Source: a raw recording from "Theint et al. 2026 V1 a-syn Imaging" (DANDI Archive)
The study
Lewy body dementias involve alpha-synuclein aggregates in cortical neurons and impaired visual perception. Thy1-jRGECO1a mice were injected in primary visual cortex (V1) with alpha-synuclein pre-formed fibrils, which seed aggregates, or a control solution, and imaged awake through a cranial window over the following months.

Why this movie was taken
It is one of many recordings of spontaneous or visually evoked activity; this one is at 5 months, in upper layers of V1. The file does not give the injection. jRGECO1a, a red calcium indicator, brightens in neurons and their processes when they fire; it does not report aggregates. Left: fluorescence. Right: same field, rise above each pixel's 30th percentile (black 0%, white +60%); faint flickering grain is photon noise, and falls below baseline cannot show. By protocol, gratings in one of 8 directions appeared to the opposite eye for 1 s, with 3 s of gray between; onsets and directions are not in the file. The clip is a 59.6 s excerpt: 150 frames, each averaging 4 raw frames (10 per s), so about 0.4 s apart. Pixels are 1.1 µm. Frames were rigidly aligned; motion in depth and bleaching are uncorrected.

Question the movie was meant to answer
How does cortical alpha-synuclein pathology affect neuronal activity in V1 during visual stimulation?

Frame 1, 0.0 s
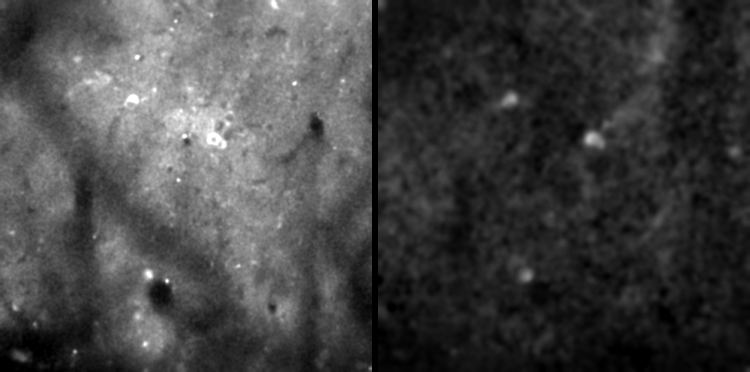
This is upper-layer V1 of an awake mouse, where excitatory neurons receive input relayed from the retina through thalamus and layer 4, plus local and feedback input. Spikes open voltage-gated calcium channels, calcium binds jRGECO1a, and fluorescence rises quickly, then decays; in layer 2/3 cells of Thy1-jRGECO1a mice the half-decay was 110–180 ms [PMC6181368]. Neurons here typically prefer particular grating directions, so a stimulus should recruit a subset of cells along with broader neuropil, the mesh of axons and dendrites. Alpha-synuclein is normally a presynaptic protein that helps regulate vesicle release. Seeded aggregates could weaken synapses or disturb the excitation–inhibition balance, so activity might fall or rise. This animal's injection is unknown.

Neuropil fills most of the field, and unlabelled blood vessels cut dark bands and holes through it. Few cell bodies stand out; the clearest is a ring-shaped one near the centre, consistent with indicator kept out of the nucleus. The small, steady-looking bright dots may be processes or indicator accumulated in lysosomes, which is known for jRGECO1a [PMC4846379].

The network is moderately active: neuropil sits about 8% above its baseline across the field, so many axons and dendrites probably hold raised calcium. The ring-shaped cell, a crescent-shaped neighbour and a spot beside the round vessel rise further, roughly 20–35%, probably from recent firing. A faint band reaching from near the ring toward the top may be active neuropil, or a slight depth shift along a vessel edge.

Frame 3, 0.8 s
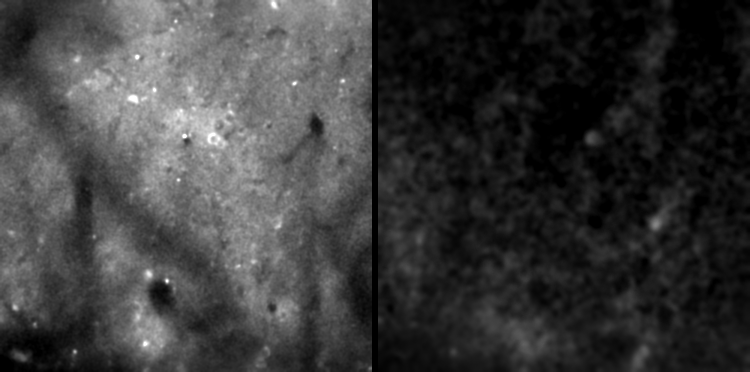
The active cells and the neuropil are returning to baseline together, as firing slows. The ring-shaped cell falls from about 35% to 13% by 0.8 s, its adjoining lobe and the vessel-side spot fall with it, and the crescent-shaped cell drops to near the level of its surroundings. Neuropil declines over the same time, from about 8% to 5%. Jointly falling cells and neuropil fit the end of a shared bout of activity, with pumps and exchangers clearing calcium and jRGECO1a releasing it.

The upper neuropil dims most, while patches near the bottom stay or become faintly raised, so the decline is uneven; a slight tilt of the brain could add to that. The ring stays hollow and the fine vessel branch keeps its contrast, so a focus change need not be invoked for the cells.

A small spot with a short tail brightens below and to one side of the ring at 0.8 s. It may be a dendrite or small cell becoming active, or a structure entering focus. Nothing resembles a new, broad, stimulus-driven recruitment of neurons.

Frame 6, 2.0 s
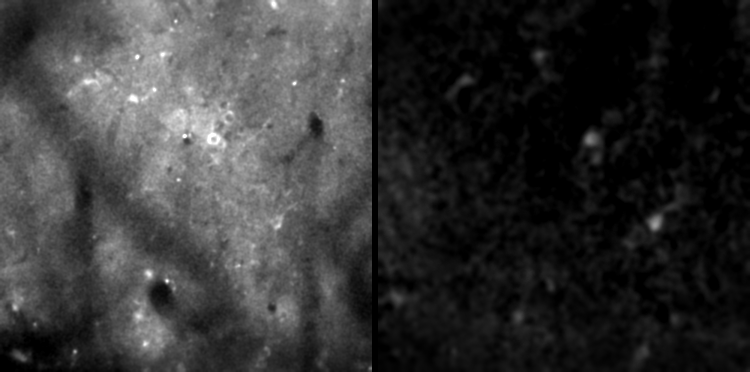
Activity remains sparse, with two small structures brightening again while the surrounding neuropil stays low. The spot with a tail persists at 1.2 s, nearly fades at 1.6 s, then returns at 2.0 s brighter than before, its thin process more distinct. This fits a neurite, or a small cell with a dendrite, taking up calcium in a second brief burst. The ring-shaped cell stays only faintly raised until 1.6 s, then brightens at 2.0 s, perhaps from new spikes.

A small shift in depth is a possible contributor: the static texture matches the rest of the recording slightly less well at 1.6 to 2.0 s, and a curved process in the upper left sharpens. The elongated spot on the rim of the round vessel is bright only at 1.6 s and is probably motion at that edge, though a very brief neurite transient is possible. The fine vessel branch keeps its contrast, so the shift cannot have been large.

Without a broader neuropil rise, nothing here clearly marks a grating onset.

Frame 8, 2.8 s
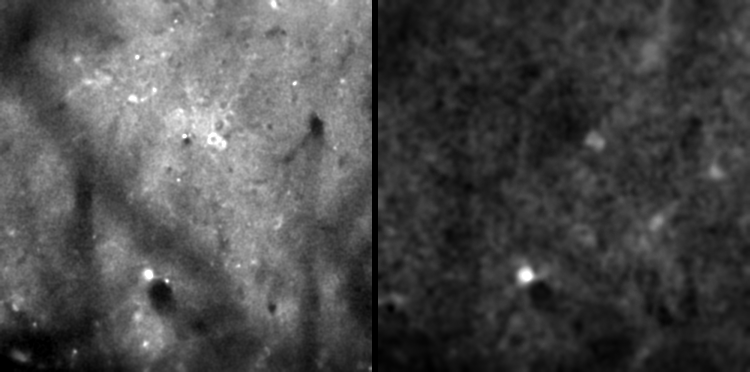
The cortical network is moving from sparse activity into a shared rise, the first onset caught in this clip. By 2.4 s, neuropil brightens to about 10% above baseline across most of the field and stays there at 2.8 s, as if many axons and dendrites were taking up calcium together. The lumens of the round and elongated vessels rise much less at 2.4 s, which argues against a simple gain change. Visual drive from a grating would fit, but so would a change in arousal or movement.

Individual structures follow different courses. The spot with a tail peaks at 2.4 s and is fading by 2.8 s, while the round spot beside the vessel rises slightly, then strongly, to about 50%, probably because a small cell body or a dendrite in cross-section is firing. A small triangular structure farther toward the side also joins by 2.8 s.

The ring-shaped cell stays modestly raised, and its neighbouring lobe climbs steadily with the neuropil, so the lobe is probably taking up calcium rather than merely coming into focus.

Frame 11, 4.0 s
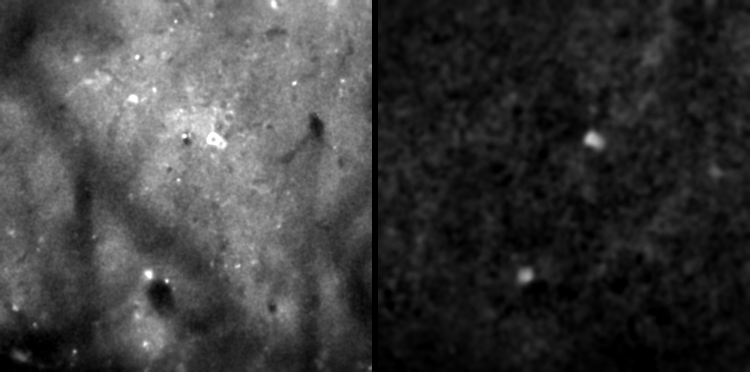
The shared rise is waning, and activity is narrowing to a few cells. Neuropil weakens unevenly through 3.2 and 3.6 s and is about half its peak at 4.0 s, so the episode has outlasted 1.5 s. The indicator clears fast in these mice, with a half-decay of 110–180 ms in layer 2/3 [PMC6181368], so a 1 s grating would need some continued or offset firing to explain it. Arousal or movement could do the same; a repeat about 4 s after the 2.4 s onset would favour the stimulus.

The ring-shaped cell follows a different course, jumping from about 21% to 38% at 3.6 s and holding at 4.0 s as the neuropil falls. Its adjoining lobe has been level since 2.8 s, so new spiking in the ring cell is likely and the two are probably separate cells, though signal could spill between such close neighbours.

The spot beside the round vessel stays high until 3.6 s, then drops sharply, probably because repeated firing stopped and calcium is being cleared. The tailed spot fades, partly returns at 3.6 s, then is lost.

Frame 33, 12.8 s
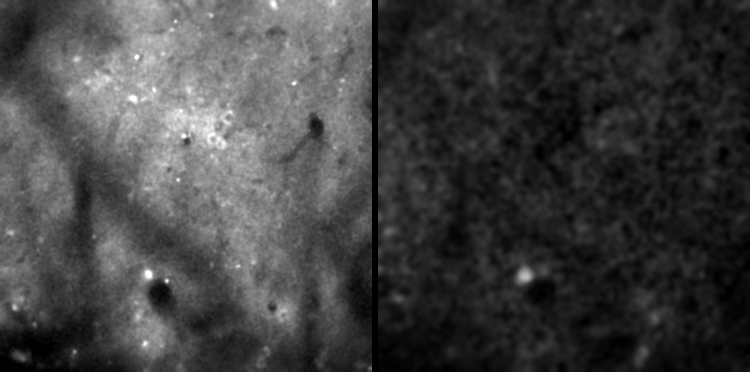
The cortex passes through two more shared rises, and the sequence now looks like one per stimulus cycle. Neuropil falls to a trough by 5.2 to 6.0 s, rises abruptly at 6.4 s and stays up until about 8.8 s, then falls again and recovers by 10.8 s. The three onsets lie at about 2.4, 6.4 and 10.8 s. This is the 4 s repeat that grating drive predicts, although arousal could also recur.

Different cells dominate each rise. In the second, the vessel-side spot is strongest, about 45% at 6.8 and 7.6 s, the ring-shaped cell rises only to about 20%, and the crescent-shaped cell fires late, at 8.0 s. In the third, the ring-shaped cell leads at 10.4 s, while neuropil is still low, and peaks near 48% at 10.8 s. Changing directions could recruit different cells, but this cannot be checked here.

A second tailed cell appears at 10.4 s, between the ring-shaped cell and the round vessel, with one long thin process. It is separate from the earlier tailed spot, which also rises, and the triangular structure joins only by 11.2 s.

The ring outline remains visible when dim at 12.8 s, so falling calcium explains its fading better than loss of focus. The vessel-side spot brightens again at 12.4 to 12.8 s with a small neuropil rebound but without the other cells, suggesting partly private drive.

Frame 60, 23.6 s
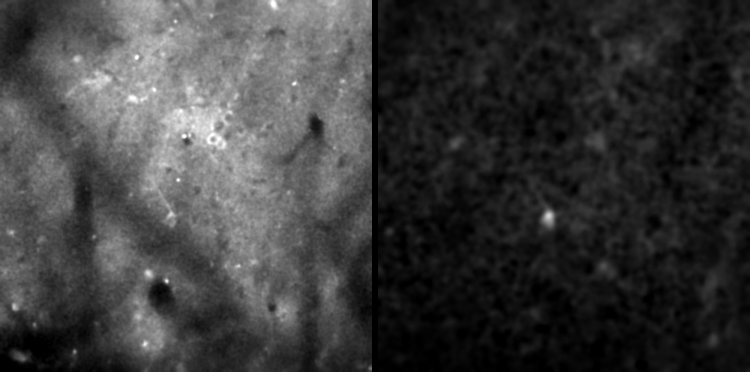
The shared rise keeps returning, while the newer tailed cell fires strongly in two successive rises. Neuropil peaks at about 15.6, 19.6 and 23.2 s, with troughs near 14.0 and 21.6 to 22.0 s, so it continues at close to one rise per 4 s cycle and grating drive gains support over irregular arousal.

The cells join selectively. The vessel-side spot is bright at 15.6 to 16.0 s and again at 20.0 s, but barely exceeds the neuropil at 23.2 s. The first tailed cell fires at 17.6 s, between neuropil peaks, with thin processes looping below it. The ring-shaped cell peaks at 19.2 s and recovers only faintly at 23.2 to 23.6 s. The newer tailed cell reaches about 40% at 20.0 s and again at 23.2 s, so it and the ring share some input but are not locked together.

At 20.0 and 23.2 s a second, fainter process extends from the newer tailed cell, so a small cell body with calcium in its dendrites fits better than a lone dendrite.

From 21.6 to 22.0 s almost the whole field sits at or below baseline. The steady dots keep their contrast and the tissue hardly shifts, so this is probably a trough of shared activity rather than lost light.

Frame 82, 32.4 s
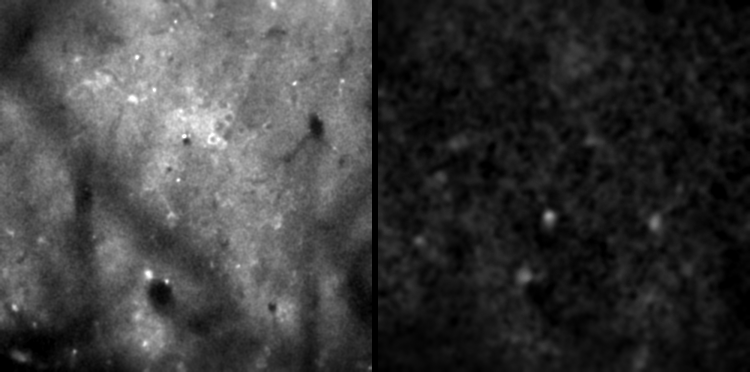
The active group is recruited in sequence within one shared rise, after a stretch in which the rhythm was weak. The newer tailed cell stays bright to 24.0 s, then neuropil sinks to its lowest so far at 25.6 to 26.0 s. The next rise is broken, weak at 27.2 s and stronger at 28.8 s, when a small structure in the upper left fires; a clean rise follows at 30.8 to 31.6 s, two cycles after the 23.2 s peak.

The ring-shaped cell brightens by 30.0 s while neuropil is still low and stays high through 31.2 s, probably through repeated spiking. The vessel-side spot is up from 30.4 s. The newer tailed cell only begins to climb at 30.8 s and peaks, with its process, at 31.6 s, as the ring cell declines. A lag of nearly a second suggests that each cell weighs common and private input differently, or responds to a different part of the stimulus.

The neuropil falls within one frame to 29.2 s, across nearly the whole field. With an indicator half-decay of 110–180 ms [PMC6181368], synchronous calcium clearance could do this without motion. By 32.4 s the newer tailed cell is fading, while the first tailed cell has brightened again.

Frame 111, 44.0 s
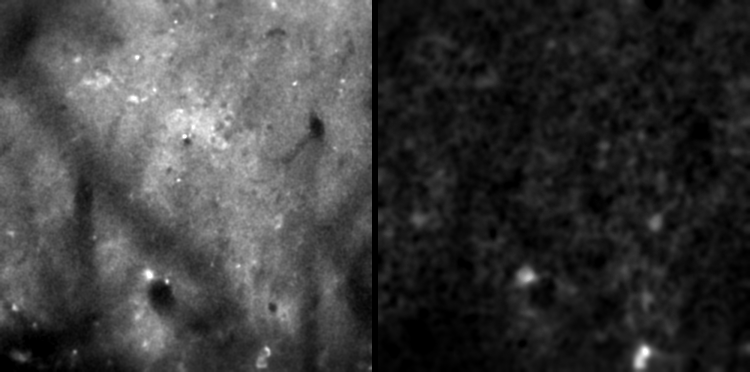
Shared rises continue, then activity passes from the newer tailed cell to a different group as the animal probably begins to move. Neuropil rises at 35.2 s and more briefly at 39.6 s, and is rising again at 44.0 s, so the spacing is near 4 s but the last rise is late. In the 35.2 s rise the newer tailed cell reaches about 37%, joined by the ring-shaped cell and a structure at the upper edge; in the 39.6 s rise the vessel-side spot responds instead.

The newer tailed cell fires again at 41.6 to 42.4 s, peaking at 42.0 s with two thin processes lit. Almost the whole field is then in a trough, so this burst departs from its usual timing within the shared rises. The vessel-side spot and a two-lobed structure near the lower edge, probably one or two small cell bodies, brighten by 43.6 s and strengthen at 44.0 s, when the first tailed cell joins.

From 43.6 s the tissue jitters sideways by under a micrometre, far more than before, which often accompanies body movement. Running can raise visual responses of V1 pyramidal cells [PMC5030095], so the new group may be movement-related, though motion could add to its signal. The ring-shaped cell is much dimmer at 44.0 s but still hollow, which favours falling calcium over lost focus.

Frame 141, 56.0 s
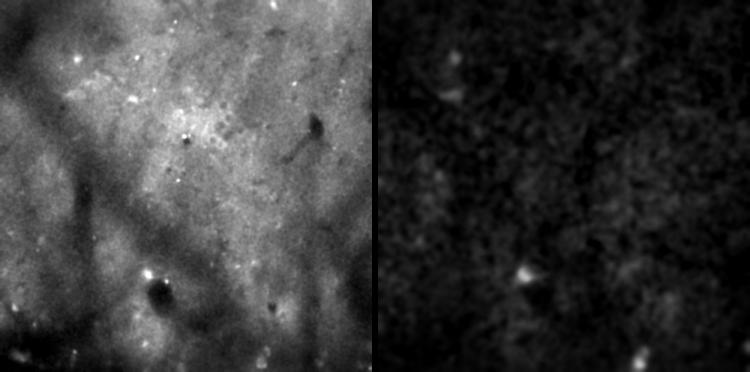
The two-lobed structure fires in two long bouts, and between them another structure takes over. The first bout peaks at about 48% at 44.4 s, with the first tailed cell and a strong neuropil rise, and collapses by 45.2 s. A structure cut by the upper edge then stays bright for much of 46.8 to 52.8 s, dipping near 49.6 s; it outlasts several changes in neuropil, so it probably receives largely private drive. Neuropil rises weakly at 47.6 and 48.8 s, then strongly but briefly at 50.4 s, when the vessel-side spot, triangular structure and ring-shaped cell respond.

After a trough at 53.2 to 54.0 s, the two-lobed structure and the first tailed cell lead the next recovery at 54.4 s. Neuropil is up across the field at 55.2 s. The vessel-side spot and a small cell in the upper left peak at 55.6 s, and by 56.0 s neuropil is falling while the vessel-side spot stays bright.

The sideways jitter stops within about two seconds of the first bout and returns from 54.4 s with the second. This coincidence suggests that movement or arousal drives the two-lobed structure, though tissue motion may contribute. The steady dots keep their contrast in the 54.0 s trough, so that low is probably not lost light. The neuropil peaks wander by about a second around a 4 s cycle.

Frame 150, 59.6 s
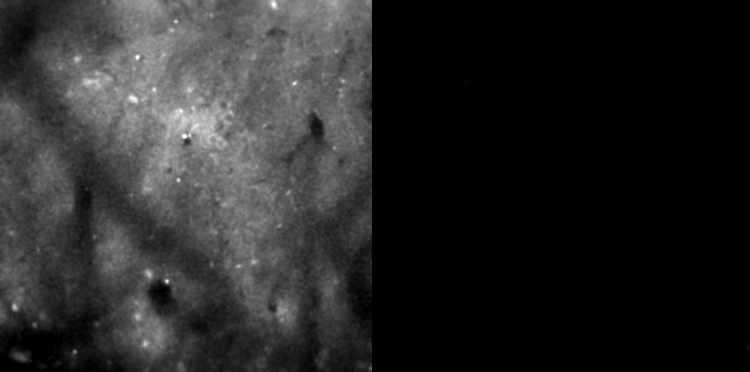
The clip ends with two small structures outlasting unsteady shared activity before the field falls quiet. The two-lobed structure declines unevenly from 56.8 s and is gone by 59.2 s, consistent with calcium clearing after firing slows. The vessel-side spot falls to baseline by 57.2 s, then brightens at 58.0 s with a field-wide neuropil rise and stays bright at 58.4 s after the neuropil has gone, so it shares that input but responds for longer.

The neuropil rises at 56.8 s, most in an arc around the small vessel near the two-lobed structure, falls below baseline by 57.2 s, and rises again by 58.0 s. The fast indicator could follow so abrupt a drop, but the tissue is still jittering sideways until about 58.4 s and the steady dots also lose contrast here, so motion probably contributes. These rises, about 1.2 s apart, do not follow a 4 s cycle; movement or arousal may overlie the visual drive.

The last frames, from 58.8 s, are a quiet trough with almost nothing above baseline. One unassigned animal cannot show what the pathology does.

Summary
V1 neurons combine visual, local and state-related input, and calcium entering with their spikes brightens jRGECO1a. Here a set of small cells fired in brief bursts above a neuropil signal that rose and fell together across the field. The neuropil rhythm has a period close to 4.0 s, the stimulus cycle, with single rises early or late by up to about a second. A second grating recording from this mouse shows the same rhythm, and its spontaneous recording from a month earlier does not, so grating drive is very likely although onsets are not recorded. In other work, V1 neuropil responds to gratings more reliably than neighbouring cells [PMC5519560]. Cells joined selectively: the ring-shaped cell mainly up to 36 s, the vessel-side spot in most cycles, one tailed cell intermittently throughout and a second tailed cell mainly from 10 to 42 s. A structure at the upper edge fired from about 47 to 53 s, and a two-lobed one at 44 s and 54–58 s. Steady dots keep their contrast through most field-wide troughs, which therefore probably reflect falling activity rather than light loss; motion matters most around 44 s and from 54 to 58 s.

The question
This movie does not answer how alpha-synuclein pathology affects V1 activity. It shows that at 5 months this cortex still carries a visual-cycle rhythm in its neuropil and has active cells. The injection is unknown, jRGECO1a does not show aggregates, and no animal in the comparison is assigned to control. Sparse cell activity could be normal for this depth, or reflect pathology, few cell bodies in focus or weak expression. Directions are missing, so tuning cannot be measured. Movement late in the clip further limits activity estimates.

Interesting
1. The vessel-side spot responds on most cycles but weakly or not at all near 23 and 47 s, while neuropil still rises. Relative to its surroundings its later responses, near 44 and 58 s, match many early ones, so steady adaptation is unlikely. It could be direction-tuned, or fail on some trials. Moderately confident about the pattern, low on cause. Test: align many repeats to stimulus direction, with pupil and running records.

2. The two-lobed structure's two long bouts coincide with the only two spells of sideways tissue jitter. Movement or arousal may drive it, or motion may inflate its signal. Moderate confidence in the coincidence, low in cause. Test: record running, and add a calcium-insensitive second label.

3. The second tailed cell fires strongly in the rises near 20, 23, 32 and 36 s, yet its burst at 42.0 s falls in a trough, shortly before the jitter begins. That one exception could be spontaneous or state-related. Low confidence. Test: compare its bursts with stimulus and movement times across many trials.

